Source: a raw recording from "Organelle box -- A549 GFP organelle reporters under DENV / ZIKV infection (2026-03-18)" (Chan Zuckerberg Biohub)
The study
Live A549 human lung adenocarcinoma cells, each well carrying one GFP-tagged organelle marker, were imaged in 3D every 6 hours on a spinning-disk confocal, in two uninfected wells, a Dengue-virus well and a Zika-virus well.

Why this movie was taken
It is one field of an uninfected control well (B4), one of 17 uninfected fields with this marker, collected for comparison with infected wells. No virus was added here. It was not chosen for what it shows and may be uneventful. Left panel: GFP-tagged ATG101, a marker for autophagosome formation sites, as a maximum projection that may not span the cells' whole depth (gamma 0.7, fixed contrast; the brightest parts can saturate). Right panel: label-free phase of the same field, one plane, reconstructed from brightfield. Only 4 frames, at 0, 6, 12 and 18 h after the first; 0.353 µm per pixel. Cells can move, divide or detach unseen between frames. No correction for bleaching, drift or focus was added. There is no nuclear or membrane channel.

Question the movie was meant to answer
In uninfected cells, how are the ATG101 signal and the cells' number, shape and arrangement at each time point, and do they change over 18 h?

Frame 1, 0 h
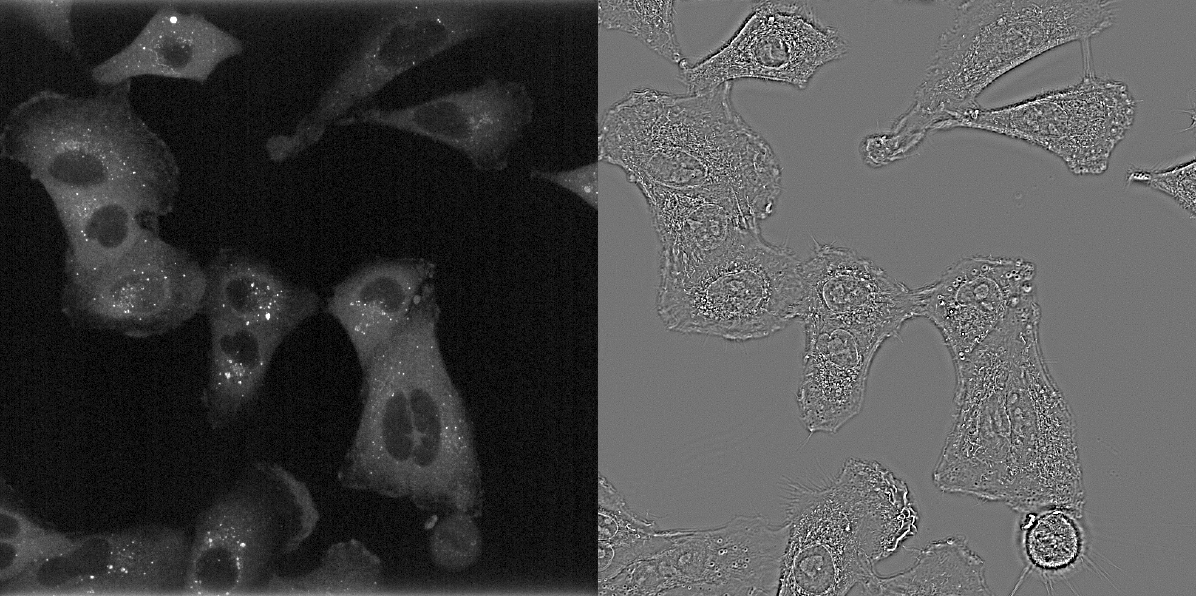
These A549 lung adenocarcinoma cells are running autophagy at a basal level, each to a different extent. ATG101 partners ATG13 in the ULK1 complex, with ULK1 and FIP200. From other work, most of the complex is cytosolic, and when nutrient or stress signals release ULK1 from inhibition it gathers briefly at ER-associated sites where an autophagosome begins. Diffuse GFP therefore reports the cytosolic pool, and puncta report candidate initiation sites. This control asks how both vary without virus, as a baseline for Dengue and Zika wells.

At 0 h ATG101 fills the cytoplasm and is low in most nuclei, which stand out as dark ovals. Many cells carry only scattered fine puncta, whereas the two nuclei of the small central group, perhaps recent sisters, have larger, brighter clusters beside them. Those clusters could be grouped initiation sites, but also tagged-protein aggregates or autofluorescent lysosomes; single frames cannot separate them, since ATG13, the partner of ATG101, stays at an initiation site for only about 3 minutes (PMC7138195).

The cells, with about sixteen nuclei in view and several cells cut by the field edge, are spread and sparse, joined in small groups with open substrate over nearly half of the field. One has a ruffled leading edge. One cell is rounded with fine retraction fibres, so it is probably in mitosis, although no chromosome plate is resolved and detachment or early death is possible. Two nuclei lie side by side in the large cell body above it, suggesting binucleation or two unresolved neighbours.

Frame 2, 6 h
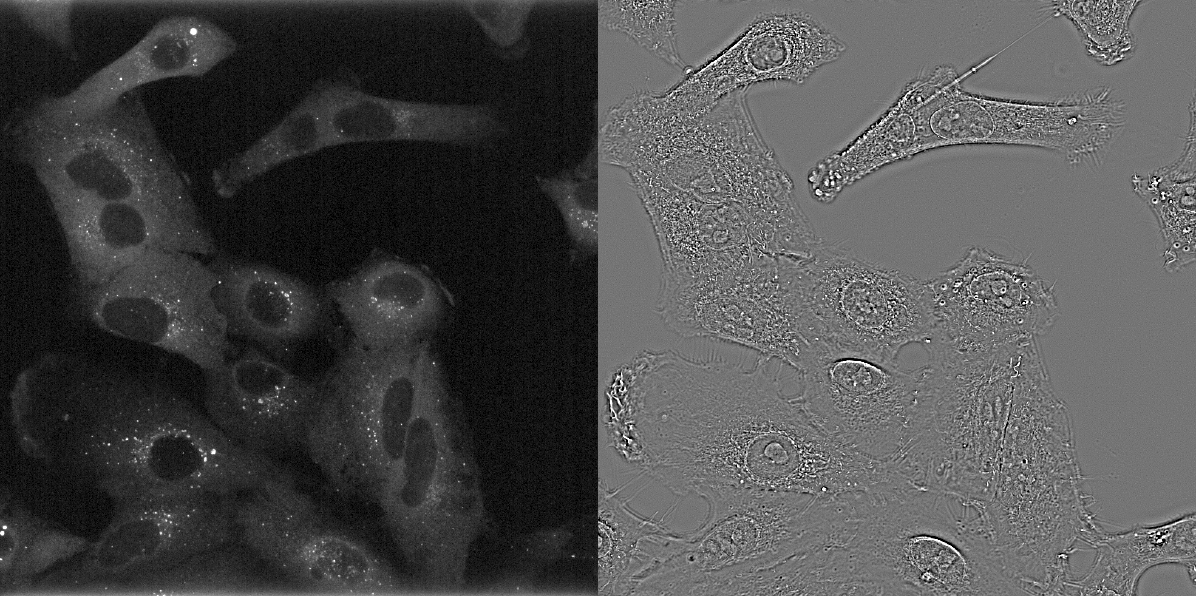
The cells have kept spreading and migrating, and the lower half of the field is now much more continuously covered, roughly 80% against 50% at 0 h, while the upper half has hardly filled. About sixteen nuclei are still in view, so spreading and movement rather than added cells account for most of this. A broad cell with a ruffled lamella fills what was open substrate, though its identity and route are lost in the 6 h gap. The two central nuclei lie farther apart, each in its own cell body. Two upper cells now look joined end to end. The rounded cell is gone from its place; it may have divided and respread, moved or detached.

ATG101 stays mostly cytosolic at an unchanged level, with no field-wide rise in puncta, consistent with continuing basal autophagy. Puncta still gather beside nuclei, densest in the broad cell, while the largest spots of the central pair are smaller than before, so those structures moved, dispersed or turned over. The upper-left cell still has one very bright spot near its nucleus. If it is the same spot, it has far outlasted a typical initiation site, favouring an aggregate or lysosome. The paired lower-right nuclei have slid lengthwise past each other, their centres now about 17 µm apart instead of 10, and a long phase boundary runs between them, so they more probably belong to two closely apposed cells than to one binucleate cell.

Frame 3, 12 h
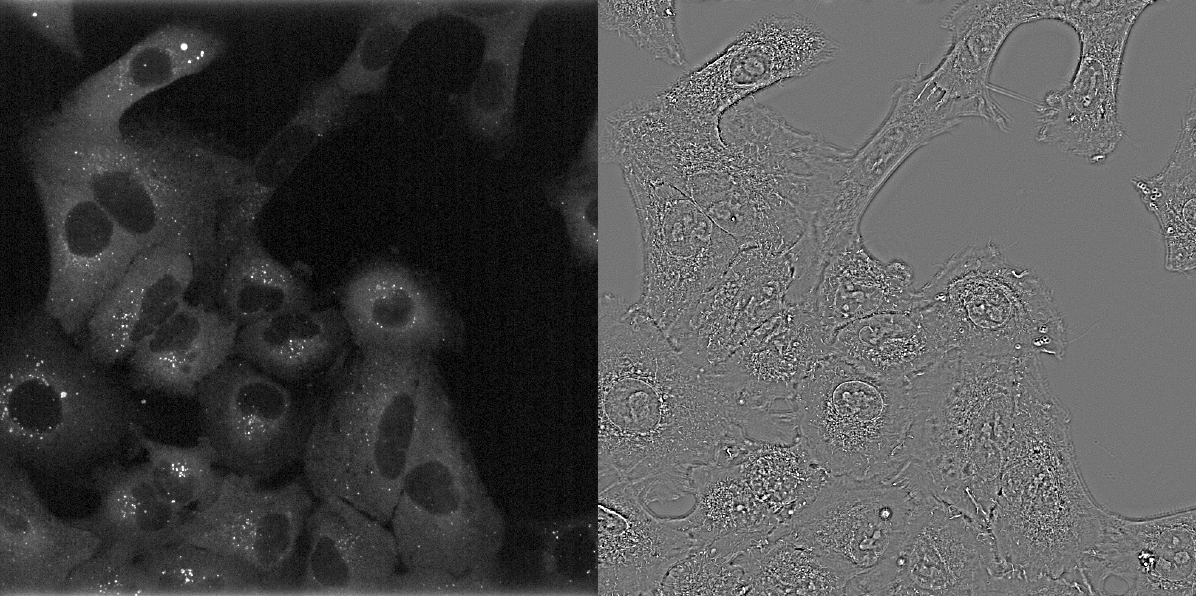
The cells have probably been dividing while they close up the lower field. Several nuclei that stood alone at 6 h are replaced by close pairs, and visible nuclei rise from about sixteen to about twenty-three. In three such pairs, ATG101 puncta lie on opposite outer sides, a mirror arrangement that suggests recent sisters whose puncta collected near each centrosome. No mitosis was caught, so migration could explain some pairs.

The broad cell has apparently crawled about 50 µm toward the side of its earlier ruffled lamella. It kept its perinuclear ring of puncta and one large spot beside its nucleus. The upper-left cell's bright spot also persists, further favouring aggregates or lysosomes for the largest spots. The upper elongated cells have probably stretched into a bridge joining the groups.

Cytosolic ATG101 remains similar, and the added clusters track the newly paired cells rather than a field-wide induction. The lower-right nuclei have drawn farther apart, to about 23 µm, and a dark cleft low in ATG101 now separates their cell bodies below, further weakening binucleation. A thin phase boundary likewise runs between the two adjacent upper-left nuclei, which therefore probably belong to separate cells.

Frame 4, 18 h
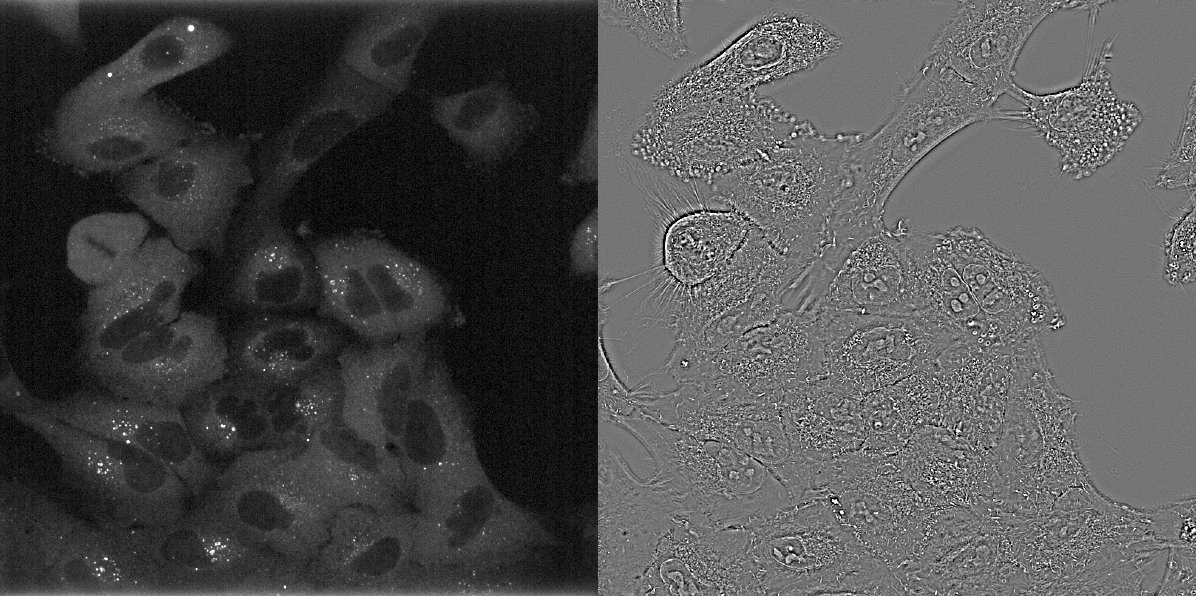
The cells are still cycling, and one is now caught in mitosis. At the left edge of the group, a rounded cell anchored by radiating retraction fibres holds a straight dark bar where chromosomes exclude ATG101, almost certainly a metaphase plate seen edge-on. It lies where one of the paired upper-left cells stood at 12 h, so it is probably that cell; the upper-left group has otherwise rearranged, and its other members cannot be matched. Its ATG101 is nearly uniform, with about five faint puncta where equal areas of adjoining interphase cells hold 17 to 25. Other work found autophagosome initiation repressed in mitosis, probably by CDK1 (PMC7138195), although another study also found ULK1 and ATG13 diffuse in mitotic cells but concluded that CDK1 promotes mitotic autophagy (PMC7282624). One cell cannot settle this, and rounding may carry puncta outside the projected depth.

Division probably also produced two new nuclear pairs where single nuclei stood at 12 h, one in the right-hand lobe and one in the centre, both with clusters on opposite outer sides. The left-centre pair still shows its mirrored clusters, so that arrangement can outlast a 6 h interval. The broad cell and its large spot are gone, probably over the nearby field edge, so their persistence cannot be tested further.

The lower field is no more covered than at 12 h and keeps a bare gap at its left, while an upper-right cell has compacted with a blebby margin and an upper-left cell has a beaded, retracting one. Perinuclear clusters still vary between cells without field-wide induction, so ATG101 distribution appears stable despite growth and crowding.

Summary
ATG101 belongs to the ULK1 complex, which other work shows is mostly cytosolic and gathers briefly on ER-associated sites to start autophagosomes. Here ATG101 stays mainly cytosolic, low in nuclei, with puncta that vary from cell to cell, consistent with basal autophagy; without flux measurements, its rate is unknown.

At 0 h, spread cells form small groups, and one cell is rounded. By 6 h they have spread or migrated into the lower field. By 12 h close nuclear pairs appear, three with puncta on opposite outer sides, probably recent sisters. At 18 h another rounded cell shows a likely metaphase plate and further pairs have appeared. Two long lower-right nuclei that looked binucleate at 0 h probably belong to two neighbours: a phase boundary runs between them at 6 h, and they are farther apart by 12 h, with a cleft between their cell bodies.

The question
Largely answered for this field. Visible nuclei number about 16, 16, 23 and 26 at 0, 6, 12 and 18 h, rising through probable division plus migration across the field edges, in unknown proportions. Cells change from sparse, spread groups (0 h) to broad, advancing cells (6 h), then to a closing (12 h) and crowded but not fully closed sheet (18 h). They cover roughly 53, 68, 74 and 76% of the field; most of the filling is in the lower half between 0 and 6 h, and the upper right stays open.

All four frames show diffuse cytosolic ATG101 with uneven perinuclear puncta. Its median level in cells changes little, and detected puncta stay at about 510 to 570 per field while covered area and nuclei increase, so there is no field-wide induction. Puncta per cell area fall here (about a third) and in two other uninfected fields measured the same way, one from the other well, as cells spread and fill the field; this need not mean less autophagy. Six-hour gaps hide initiation events, and three fields cannot define the uninfected baseline.

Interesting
1. The upper-left cell carries a very bright ATG101 spot, about 2.2 µm across and saturated, in every frame. If it is one structure, it far outlasts normal initiation sites, where ATG13 stays about 3 minutes (PMC7138195), suggesting an aggregate or autofluorescent lysosome. Confidence is moderate. Minute-scale imaging, untagged controls, and FIP200, WIPI2 and LAMP1 co-labelling would test this.

2. The 18 h metaphase cell shows nearly uniform ATG101, with about five faint puncta against 17 to 25 in equal areas of adjoining interphase cells, while probable sisters carry mirrored clusters. The rounded 0 h cell is more mottled and shows no plate, so it adds little. Initiation sites may disperse in mitosis and regather near centrosomes, or rounding may carry puncta outside the projection. Published work disagrees on whether CDK1 represses (PMC7138195) or promotes (PMC7282624) mitotic autophagy. Confidence is low for dispersal, moderate for the mirrored arrangement, which the left-centre pair keeps from 12 to 18 h. Imaging through division with centrosome and DNA markers, measuring puncta in full 3D, would separate these.

3. At 18 h, the compacted upper-right cell and an upper-left cell have beaded, blebby margins, without matching bright ATG101 puncta. A blebby cluster also appears in another field of this well at 12 h. This could be retraction, imaging stress or early death. Confidence is low. Shorter intervals, annexin V or caspase reporters, and comparison with unilluminated wells would help.

